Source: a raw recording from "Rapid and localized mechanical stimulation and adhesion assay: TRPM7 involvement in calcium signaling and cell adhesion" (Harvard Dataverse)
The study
The authors built a device that vibrates a soft gel close to a cultured cell, and used it on human umbilical vein endothelial cells (HUVECs) to test how substrate adhesion and the ion channel TRPM7 bear on the calcium response to mechanical stimulation.

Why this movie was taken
It is one of many single-field recordings comparing TRPM7 siRNA with non-targeting siRNA; this is the non-targeting control, electroporated 2 days earlier. The gel is fibronectin-coated polyacrylamide (20 kPa), at 37 C. Left: DIC. Right: same field, YPet/ECFP ratio of the Cameleon FRET sensor (higher = more calcium), log colours: blue <=1.5, cyan 2.0, green 2.7, yellow 3.7, red >=5. Brightness follows sensor fluorescence; colour in dim areas is unreliable. 40x widefield, about 0.4 µm per pixel (inferred). 18 unevenly spaced frames, 0-431 s: every 30 s to 150 s, a gap, then 222 s onward at 6-13 s, and 30 s again after 281 s. One stimulus is logged in the gap (frames 6-7): a glass probe set 6 µm from the cell edge vibrates at about 207 Hz and is lifted. The vibration is not filmed and the probe position is not logged. Channels are smoothed and background-subtracted; no bleach or drift correction.

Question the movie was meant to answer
Does the calcium ratio in this control cell differ before and after the stimulus, and if so where and for how long?

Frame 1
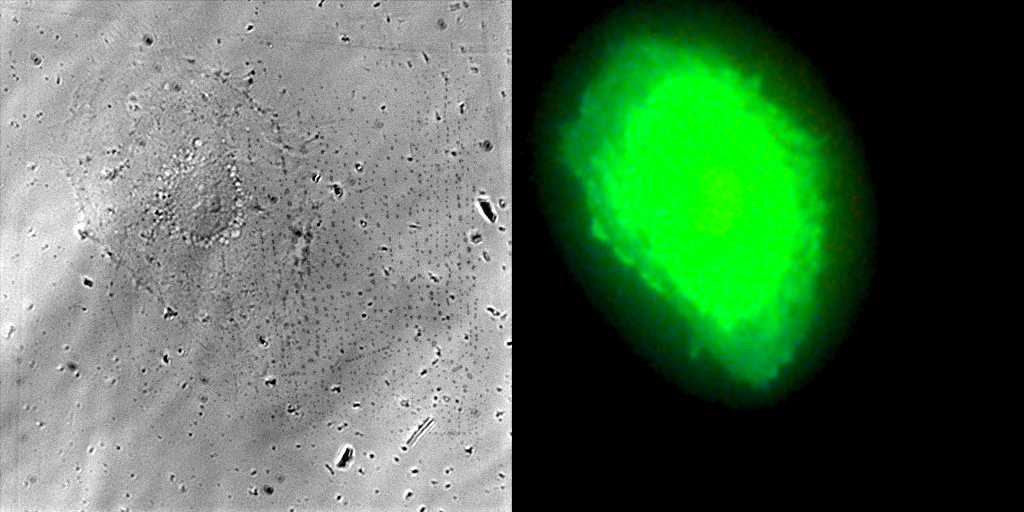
This is a single human umbilical vein endothelial cell, spread thin on fibronectin-coated gel with no sensor-expressing neighbour touching it, so any calcium signal should arise within this cell. Its nucleus lies centrally, ringed by refractile vesicles and granules, and a thin lamella extends outward to a margin that DIC barely resolves, running nearly straight in places as if held between adhesions.

At rest, endothelial cells keep cytosolic calcium near 100 nM by pumping it out across the plasma membrane and into the ER. In other work, force reaching the cell through integrins and the cytoskeleton can open calcium-permeable channels, and store release may amplify the entry. TRPM7 is one candidate channel; the non-targeting siRNA should leave it intact here. Vibrating the gel beside the cell will test whether force carried through the substrate is enough to raise calcium.

Before stimulation, Cameleon reports an almost uniform ratio of about 2.7 across the cell body, with no hot spot or wave, consistent with quiet resting calcium, though one frame cannot exclude slow oscillations. The ratio is marginally higher over the nuclear region and lower toward the thin rim, where weak fluorescence makes it unreliable; neither difference can yet be read as a calcium gradient.

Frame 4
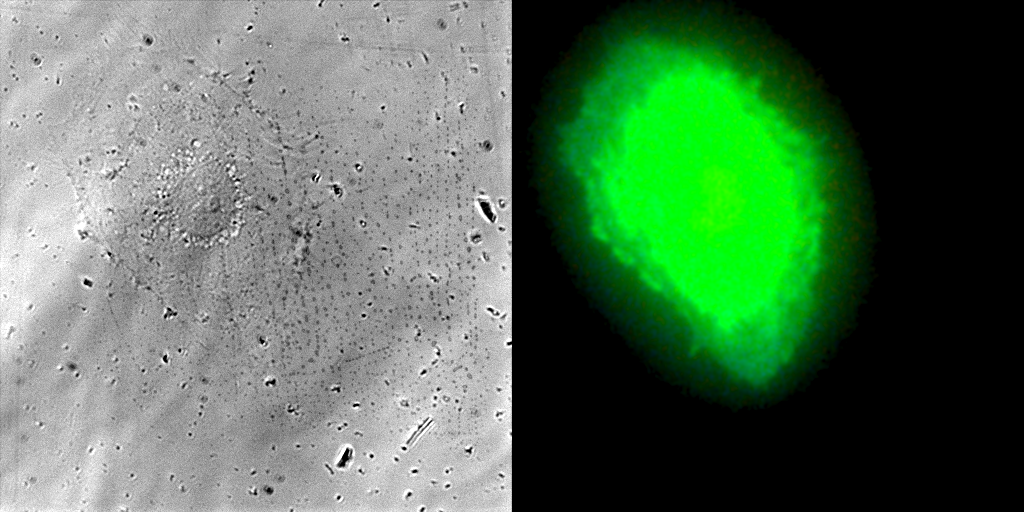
The cell holds its calcium steady, with leak into the cytosol apparently balanced by extrusion and ER uptake. Cameleon stays near 2.7 across the cell body, wavering by about half a percent and ending the 90 s where it began, and no wave or local rise appears. This weakens the earlier concern about slow oscillations, although sampling every 30 s could miss brief, local calcium puffs.

The nuclear region keeps its small excess, about 4% above the cytoplasm around it, so this is not a passing transient. It probably reflects a constant difference in sensor environment or cell thickness, though a small standing calcium difference cannot be excluded. The thin lamella's ratio follows the cell body without a fall of its own.

The cell is not mechanically still. The margin on the side away from the straight edge draws in by about 1 µm, its beaded border sliding past spots on the gel that stay put, as expected when actomyosin pulls an edge back between adhesions. The straight margin and the perinuclear vesicles hold their places, so the pull is local and comes before any stimulus.

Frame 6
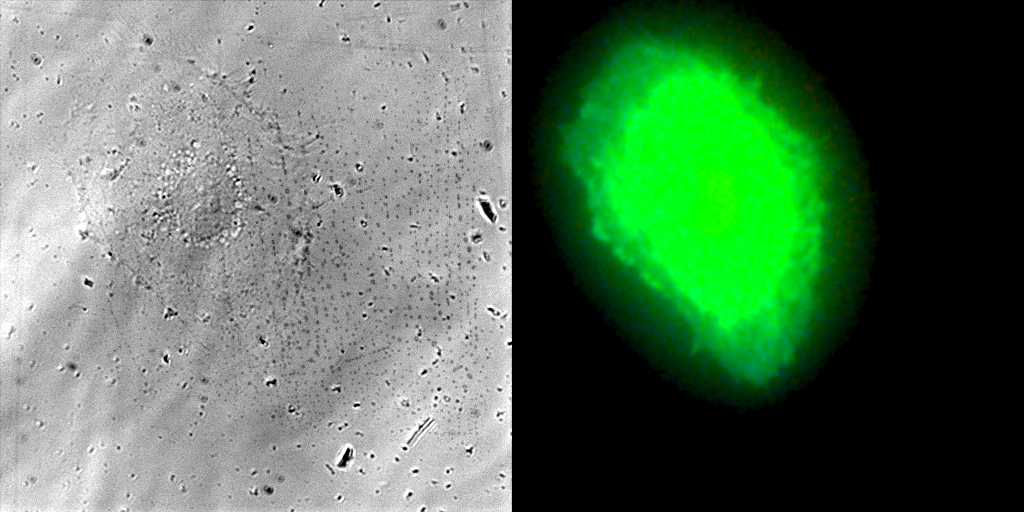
The cell is still at rest, its calcium entry and leak balanced by extrusion and ER uptake. Cameleon stays near 2.7 across the cell body at 120 s and 150 s, with no wave, hot spot or oscillation, so the quiet baseline now spans two and a half minutes.

The ratio slips by about 1% from 90 to 150 s, and the nucleus and cytoplasm slip together, so the nuclear excess itself has not faded. A fall that small, shared by the whole cell and without a moving front, is more likely slow YPet bleaching or measurement noise than a change in nuclear calcium, though a slight settling of resting calcium would look the same. Any such downward drift would work against a false rise after the stimulus, but could mask a very small one.

The margin that was drawing in has now retracted slightly more than 1 µm, while the straight margin and the perinuclear vesicles keep their places. The cell therefore goes into the stimulus with slow, local edge retraction already under way but no general contraction.

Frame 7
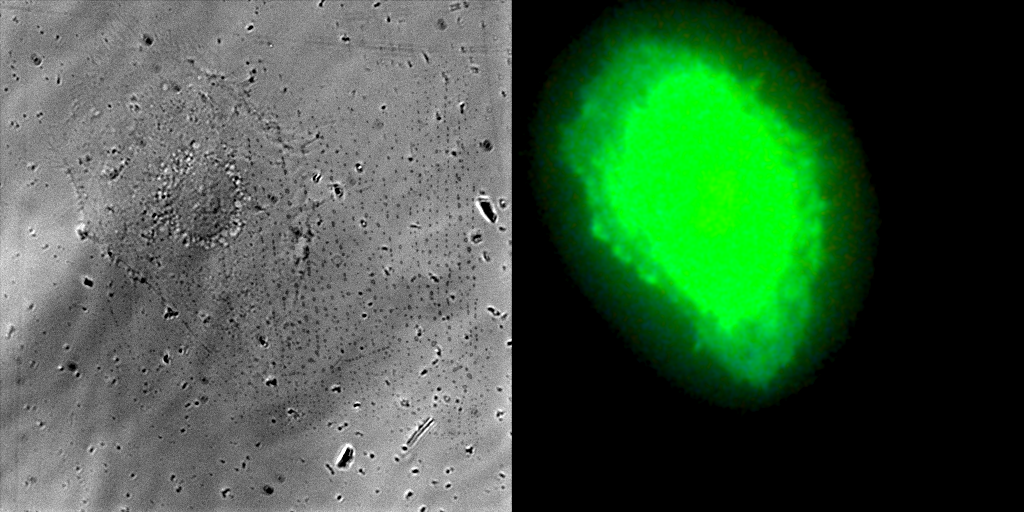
The cell shows no calcium rise in the first frame after the vibration, at 222 s. Cameleon reads within half a percent of its value at 150 s across the cell body, with no hot spot, no rise from any edge and no change in the small nuclear excess. In a sibling control cell from the same dish, the first frame after the stimulus shows a bright rise at one pole, so the assay can catch a response at this moment. Here either force through the gel opened too few channels, or any transient was cleared within the unfilmed gap.

The cell's edge did change. The straight margin on the vesicle side of the cell, flat through the rest period, now lies about 0.8 µm further in and appears as a beaded line with a dense knot, while the bare gel beside it keeps the same DIC texture despite darker illumination. The margin has therefore probably thickened and pulled in between adhesions. The vibration may have loosened adhesions or raised tension there, but the opposite margin was already retracting before it, so the timing alone does not prove a cause. The perinuclear vesicles keep their places.

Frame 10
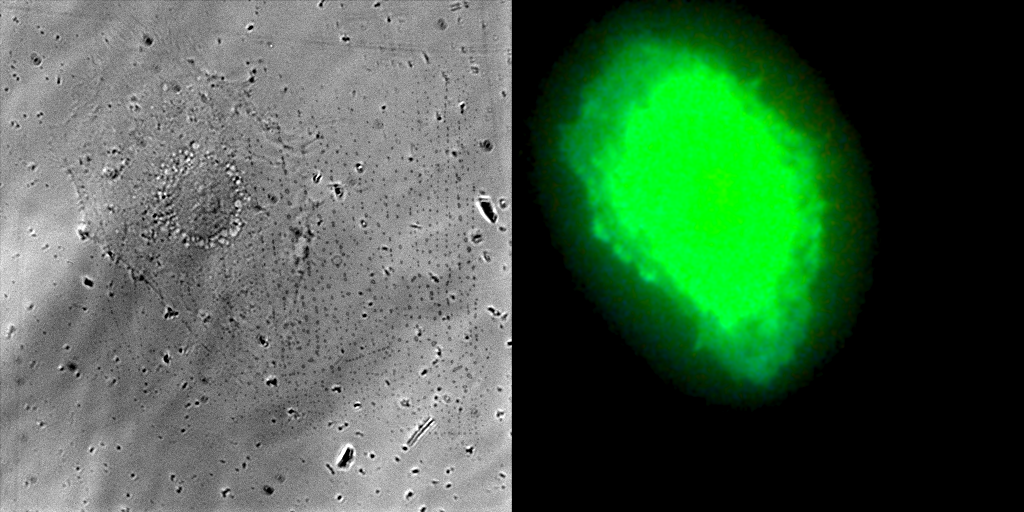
The cell still shows no calcium response about 30 s after the first post-stimulus frame. Cameleon stays at 2.65-2.67 across the cell body from 228 to 251 s, with no wave, hot spot or edge-led rise. Either force through the gel did not open enough TRPM7 or other channels to overcome buffering and pumping, or a brief transient was cleared during the unfilmed gap. Weak coupling to the probe is also possible. In an earlier study of HUVECs on vibrated gels, untreated cells all responded, most of them over the whole cell body (PMC3203865), so a silent minute is unusual for the system.

The ratio slides by about 1% since 222 s. The nucleus, cytoplasm and lamella fall together without a front, while total sensor brightness also declines. That fits YPet bleaching under faster sampling better than calcium extrusion.

The straight margin goes on drawing in slowly, and its dense knot has crept inward by about 1 µm since 222 s relative to fixed particles on the gel. Slow retraction of this edge thus continues with no measurable rise in calcium, while the perinuclear vesicles stay in place.

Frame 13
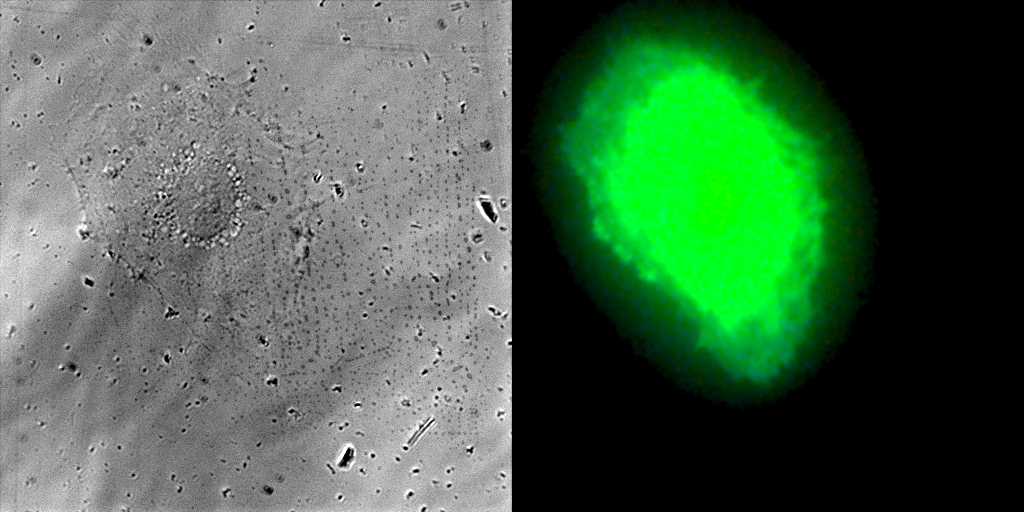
The cell stays at resting calcium through about a minute after the first post-stimulus frame. Cameleon holds at 2.65 across the cell body from 261 to 281 s, with no delayed wave, edge-led rise or oscillation, and the nuclear excess remains constant at about 4%.

Sampling at 6-13 s should have caught a whole-cell rise lasting more than about ten seconds. In other endothelial work, large store release is often followed by a plateau of store-operated entry. Its absence makes a large release hidden in the gap less likely, though a brief entry that was quickly pumped out remains possible. Weak coupling to the probe could also explain the silence, so it does not show that TRPM7 failed to open.

The ratio now sits about 1% below its value at 222 s and has nearly levelled off, which is still compatible with slow bleaching.

The retraction continues. The knot on the straight margin has moved about 2 µm inward since 222 s and the opposite margin also lies further in, leaving thin fibres attached at fixed points. The edge is being pulled in between remaining adhesions, while the perinuclear vesicles hold their places and the cell stays spread.

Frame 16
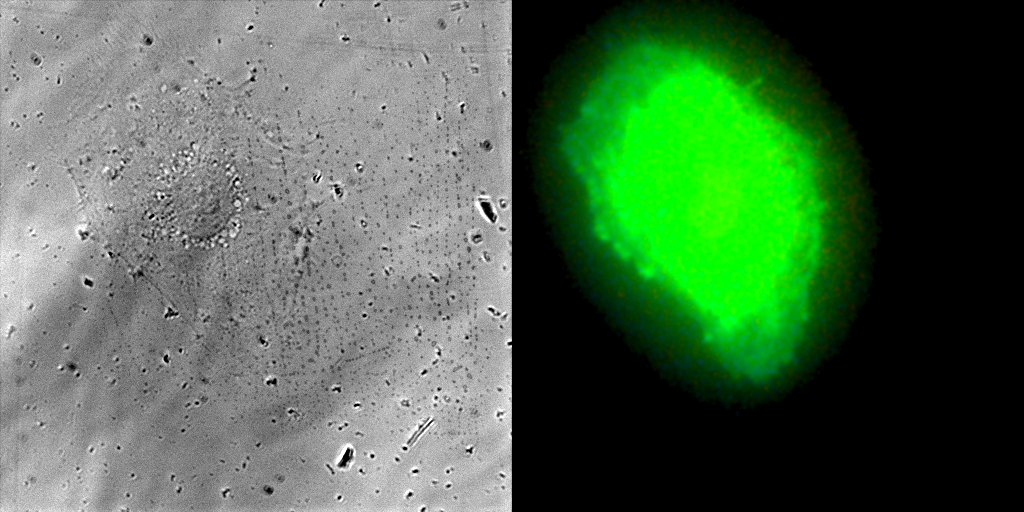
The cell's ratio now rises, late and slightly but clearly, probably as a small calcium transient. Cameleon steps from 2.65 at 281 s to 2.77 at 311 s, peaks near 2.80 at 341 s and eases to 2.77 at 371 s, about 6% above its pre-rise level at the peak. No earlier step between frames exceeded about 0.6%.

The rise is not uniform at first. At 311 s it is 7-8% at the narrow pole beside the retracting straight margin but only about 3% at the broad pole; by 341 s the broad pole has largely caught up and by 371 s the two match. That spread, over tens of seconds, suggests entry or release starting near the narrow pole and then filling the cell, though 30 s sampling hides the front. The nucleus rises in step with the cytoplasm.

Recovery of YPet from reversible bleaching fits poorly, because the peak exceeds the ratio at 0 s and the 72 s pause brought almost no recovery. The field jolted by about 0.6 µm at 311 s, so an optical or stage disturbance could contribute, but it had reversed by 371 s while the ratio stayed high. Whether this is a delayed response, a second disturbance or spontaneous activity cannot be told.

The knot on the straight margin has moved about 3 µm inward since 222 s, so slow retraction continues through the rise.

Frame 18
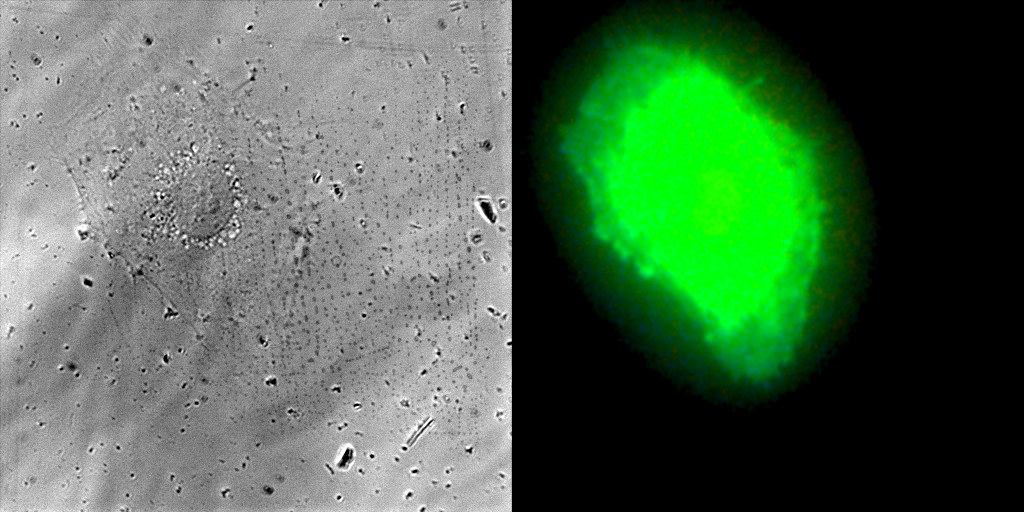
The cell is bringing its calcium ratio back down. Cameleon falls from 2.77 at 371 s to 2.74 at 401 s and 2.71 at 431 s, about 1% per frame over the whole cell, with nucleus and cytoplasm falling together. By the end it lies within 1% of the mean before stimulation, though still about 2.5% above the level just before the rise. A smooth decline over 90 s from the peak fits extrusion and ER uptake clearing a small calcium load. Because sampling stayed at 30 s, the decline also speaks against recovery from reversible bleaching, which should have levelled off. A slow optical drift remains possible.

In this control cell, then, there was no response in the first minute after the stimulus, followed by a small, late, cell-wide rise of uncertain cause. A brief transient in the unfilmed gap remains possible, and probe coupling is unknown, so this single cell says little about TRPM7.

The edge keeps reshaping. The straight margin is now about 1.3-1.9 µm inside its starting line and the opposite one nearly 3 µm, with a thin fibre left where that edge withdrew from an anchored point. The perinuclear vesicles stay in place, so this is local retraction rather than general contraction or detachment.

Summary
At rest, an endothelial cell keeps cytosolic calcium low by balancing entry and leak against extrusion and ER uptake. Force passed through adhesions can open calcium-permeable channels, perhaps including TRPM7. During the rest period (0-150 s, labelled 0-127 s) Cameleon stays at 2.68-2.70 with no wave or oscillation. The vibration falls in the unfilmed 150-222 s gap. From 222 to 281 s, under faster sampling, the cell shows no rise; the ratio slips about 1%, as bleaching would give. Between 281 and 311 s it steps up by nearly 5%, more at the narrow pole than at the broad one, becomes nearly uniform and peaks at 2.80 at 341 s, then declines to 2.71 by 431 s. The margins are not fixed: one edge retracts slowly from the start, and the straight edge beside the vesicles moves in across the gap and keeps retracting. The vesicles stay in place and the cell remains spread.

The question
The movie answers partly. In the minute from 222 s the ratio shows no local or whole-cell rise; its mean, 2.66, is about 1% below the pre-stimulus mean of 2.69. A late rise then covers the whole cell, strongest first at the narrow pole, reaching 4% above the pre-stimulus mean (6% above 281 s), above the pre-stimulus range at 311-401 s and nearly back by 431 s. It begins 59-89 s after filming resumed, so a link to the vibration is not established; spontaneous activity, a later disturbance or an optical shift remain possible. A sibling control from the same dish brightened at one pole in its first post-stimulus frame and then rose across the cell by nearly 20%, so this cell did not give that response. A transient confined to the 72 s gap cannot be excluded, the ratio is uncalibrated, and probe coupling was not verified, so the early silence does not show that TRPM7 stayed closed.

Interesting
1. The late rise starts unevenly and spreads, as entry or store release would. It exceeds the ratio at 0 s, and the 72 s pause gave almost no recovery, so reversible YPet bleaching explains it poorly. The field jolted at 311 s but was back by 371 s, before the ratio fell. Confidence is high that the ratio rose, moderate that calcium did. Separate YPet and ECFP traces, a calcium-insensitive sensor and sham probe placement would test it.

2. Two margins retract, one by nearly 3 µm starting before the stimulus, the straight one by 1.3-1.9 µm starting across the gap. The beaded line and its knot probably mark a thickened, pulled-in edge, and the late calcium rise is strongest near it. Confidence is high for retraction, low for any link to the vibration or to calcium. Traction microscopy with a membrane marker, against sham placement, would test this.

3. The nuclear region reads about 4% above the surrounding cytoplasm in every frame and follows the cytoplasm up and down. A constant offset suggests sensor environment or thickness rather than separate nuclear calcium; in HeLa cells, matched sensors found nuclear and cytosolic calcium similar (PMC8467696). Confidence is high for the pattern, moderate for its cause. A calcium-insensitive sensor and in situ calibration would separate these.

